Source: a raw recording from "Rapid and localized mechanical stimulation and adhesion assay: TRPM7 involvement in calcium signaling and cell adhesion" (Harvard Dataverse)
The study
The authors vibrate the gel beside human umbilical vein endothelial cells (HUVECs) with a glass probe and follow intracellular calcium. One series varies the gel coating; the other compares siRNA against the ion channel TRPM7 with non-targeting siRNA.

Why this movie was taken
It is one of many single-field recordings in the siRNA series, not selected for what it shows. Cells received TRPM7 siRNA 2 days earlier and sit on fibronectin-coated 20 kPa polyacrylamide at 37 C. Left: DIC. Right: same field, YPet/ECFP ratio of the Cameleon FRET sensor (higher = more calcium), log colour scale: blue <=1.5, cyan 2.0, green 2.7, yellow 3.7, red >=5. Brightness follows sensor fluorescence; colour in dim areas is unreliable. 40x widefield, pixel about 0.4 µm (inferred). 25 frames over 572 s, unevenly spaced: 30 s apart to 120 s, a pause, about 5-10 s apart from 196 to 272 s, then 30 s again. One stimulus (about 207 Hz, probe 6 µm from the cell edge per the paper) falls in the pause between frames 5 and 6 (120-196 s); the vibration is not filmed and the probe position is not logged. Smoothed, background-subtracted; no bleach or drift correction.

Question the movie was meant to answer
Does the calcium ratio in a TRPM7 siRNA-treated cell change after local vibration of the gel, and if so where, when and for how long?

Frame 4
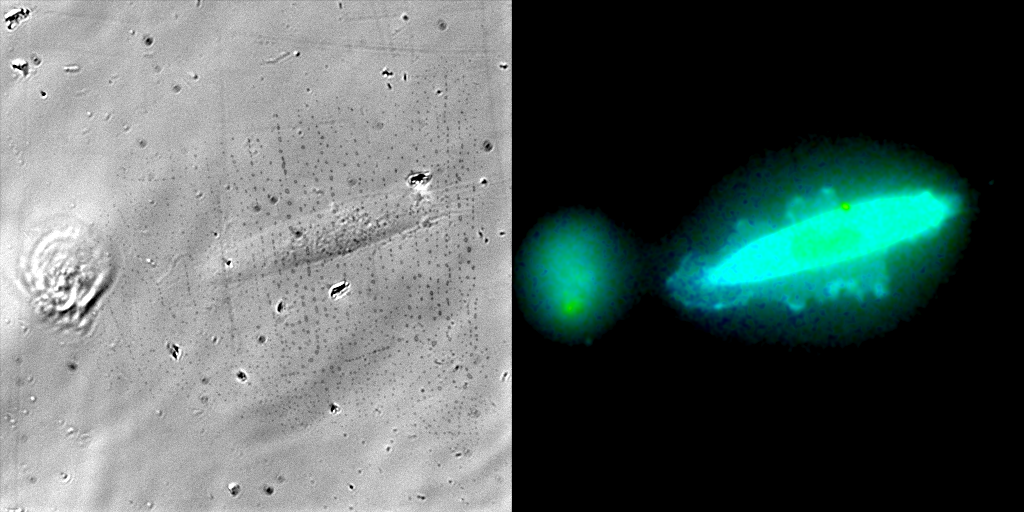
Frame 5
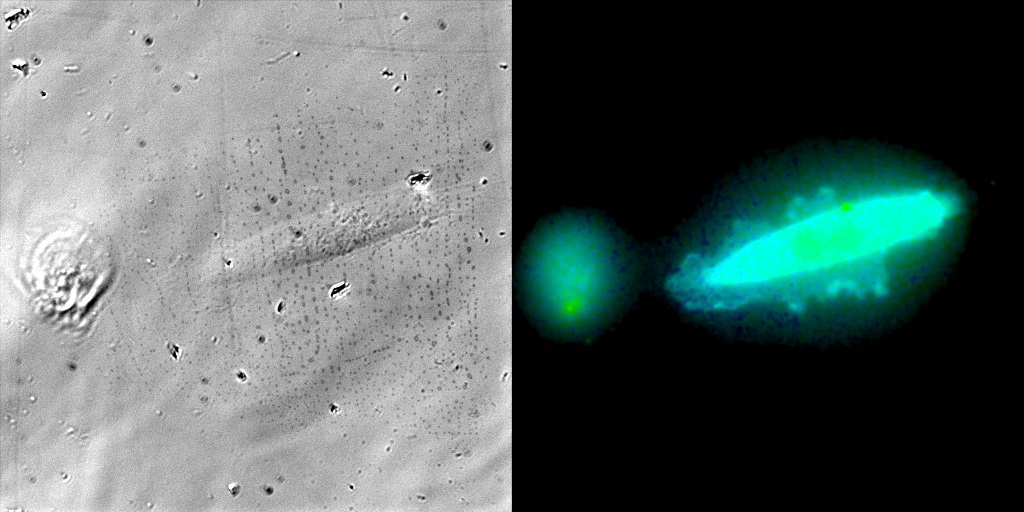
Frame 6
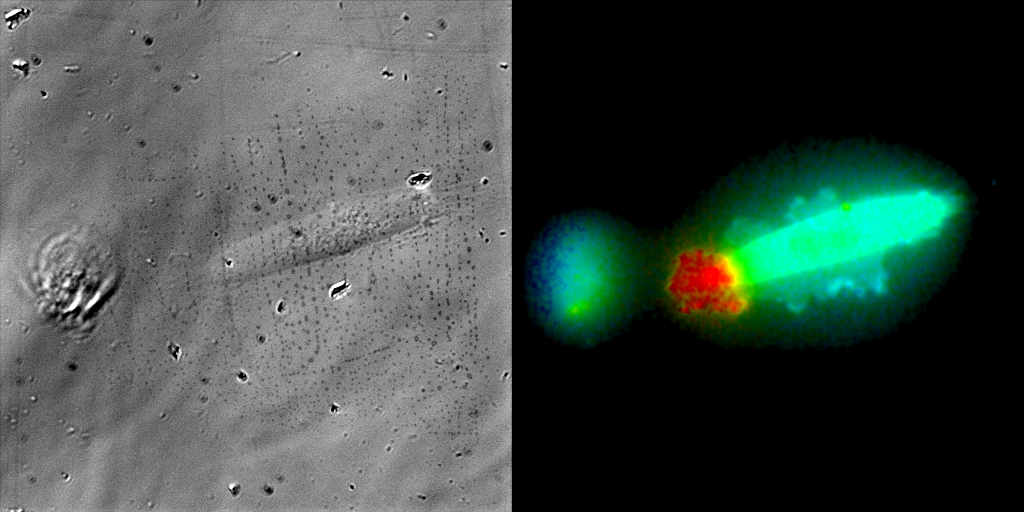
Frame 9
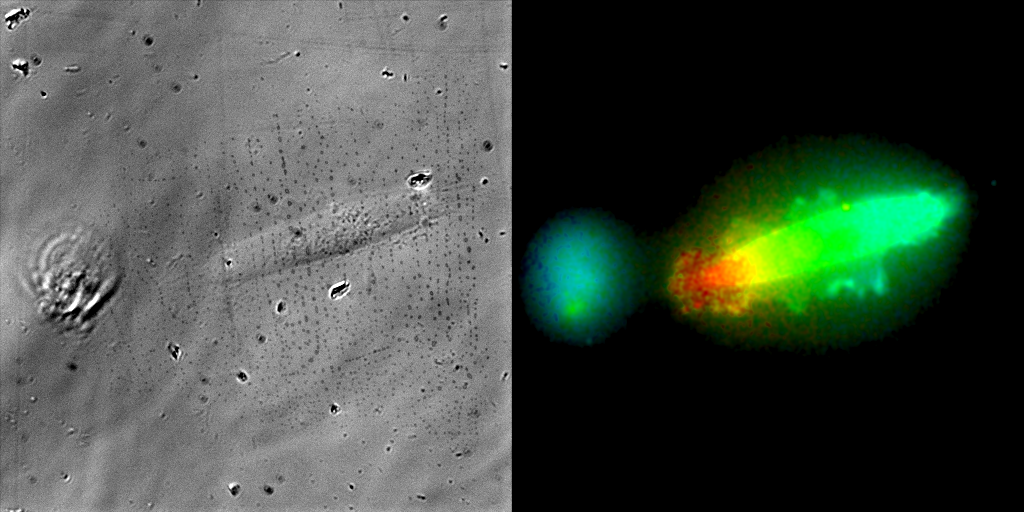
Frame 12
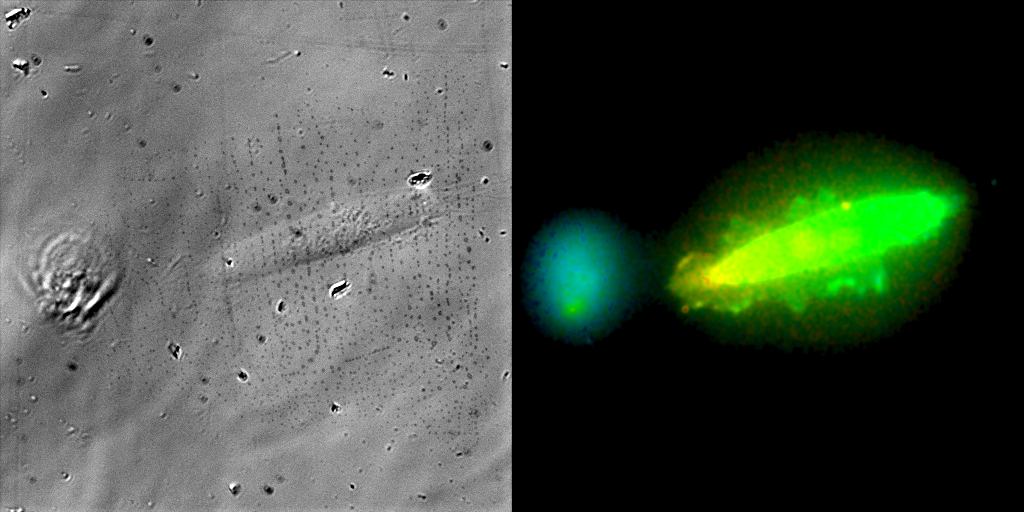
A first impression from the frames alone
Off-scale, tip-restricted calcium rise in a TRPM7 siRNA cell: channel opening or small membrane wound. Seen: the tip is at or above the top of the ratio scale in the first post-stimulus frame while the far end is near rest, and the whole-cell average later reaches about 43% above rest. The notes give about 8-14% or no rise in sibling siRNA cells and 10-20% in two non-targeting cells. Inference: such an outlier may have a different source from the ordinary response, such as a brief tear of thin lamella that reseals, residual TRPM7, another mechanosensitive channel, or local store release. Established: membrane tears admit calcium and usually reseal within seconds to a minute or so. The lamella keeps its signal afterwards, which argues against a lasting hole.

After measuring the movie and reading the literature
Strong local calcium entry spreads through one cell
In one of six blood-vessel cells examined, shaking the gel beside it was followed by a calcium rise at one end much stronger than in the other five, which then spread through the cell roughly as diffusion would; the movie cannot tell opened channels from a small tear that resealed.

What cannot be tested comes first: no dye, calcium-free medium, blocker, per-cell knockdown or probe position exists for this cell, so the source of its calcium is untested.

The rise itself is real, in 1 of 6 cells opened. In the first frame after the pause the end facing the rounded neighbour has gone from a ratio of about 2.0 to 4.5-4.8, while the opposite end has barely moved. Part of the tip is clipped, so the peak is a lower limit. The neighbour and five baseline frames are steady. Smoothing and the per-frame background step could not make a single moving front; the colour scale does limit the amplitude.

'Tip-restricted' holds only at first. The near third peaks at 201 s, the middle at 262 s and the far third at 302 s. Diffusion with D of about 22-46 um2/s describes this roughly, within the range cited for calcium, but the fitted D drifts upward and the tip later falls faster than predicted.

Compared with five siblings, the first local rise is about +140% against +2 to +68%, and the whole cell +43% against +3 to +21%. Three of five siblings, from both siRNA groups, show a weaker edge rise that drops to 33-42% by the next frame; one rises diffusely, one not at all, and one repeat stimulus gave nothing. The source paper calls a local rise typical, and the 2011 paper from the group, the nearest known work, tied responses to outside calcium and stretch-activated channels. Knockdown was partial on one blot. A strong responder is no paradox.

Was the membrane torn? Total signal still rises about 1.4-1.8-fold between 196 and 201 s in every saturation model, and the tip stays higher than diffusion alone predicts. That could be a source still open, as in laser holes that close in 5-7 s, or only a sensor lag of 2-3 s. Osteoblasts answer deformation locally and micro-injury globally, but that is another cell and stimulus. Against a tear, the tip shows no lasting sensor loss and no shrinkage; the loss test would miss about 5%.

I favour a strong instance of known local entry (about 67%), with a resealing tear at about 18%. What is new is one large case, not a mechanism. Impermeant dye in the bath would decide.

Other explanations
1. Brief membrane tear that reseals, about 18% (lowered after).
For: total signal rises about 1.4-1.8-fold from 196 to 201 s under every sensor saturation tried; diffusion alone predicts a tip excess of 2.0-2.35, observed 2.91. A source acting seconds after vibration fits holes that close in 5-7 s.
Against: a sensor lag of only about 2-3 s would give the same rise with no continuing source; the lag was not measured. No lasting sensor loss (sensitive only above about 10%), no lamella shrinkage, nothing clear in DIC.

2. Store release as the main source, about 10%.
For: established as part of global responses; the linear total stays flat for about 60 s.
Against: by maxima the far third (+38%) is under half of the near third (+102%, clipped), a 'local' response by the 2011 rule; the far end rises late.

3. Display or sensor artefact, about 5%.
Against: steady baseline and neighbour, small drift, and an equally bright same-dish sibling with no response.

Probe distance is unlogged and could set the size under 1 or the main reading.

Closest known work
Nearest: PMC3203865 (opened). Same group, cell type, sensor type and kind of stimulus; 80% of control cells respond globally, 20% locally; EGTA, gadolinium, streptomycin, thapsigargin and U73122 reduce responses. Differs: no siRNA, horizontal vibration 13 um from the cell, spread attributed to store release. Left as new: only one siRNA-treated cell with a larger rise and a rough diffusion estimate.
PMC4422584 (opened): source paper; typical local rise and averages.
PMC7895973 (opened): laser holes in MCF7 cells; closure taken as the time of maximum calcium, 5-7 s; D about 27 um2/s. Differs: known wound, other cell type.
PMC4168753 (opened): AFM on osteoblasts; deformation gives brief local rises, micro-injury global ones, sealing in 40-60 s; Gd3+ or calcium-free medium blocks both. Differs: direct indentation.
PMC6685976 (not opened; abstract): local Piezo1 flickers without external stimulus.

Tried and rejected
- Sensor-loss test at the tip: no lasting loss; with injected losses it detects 20% but not 5%.
- DIC for tear, retraction or gel mark: nothing clear between frames 5 and 7 beyond illumination change and small edge changes also seen at baseline.
- Clipping or saturation as the cause of the rise from frame 6 to 7: total still rises in all models tried. Sensor lag as the cause: not rejected, 2-3 s would suffice.
- Self-sustaining wave: not needed, though diffusion fits only roughly.
- Rendering: smoothing of 1.5 px cannot make a front tens of um long; clipping hides the true peak; body saturation blocks a whole-cell leak test; raw channels unavailable.
- Two populations of responders: not testable with six cells.
- A sonoporation search gave nothing closer.

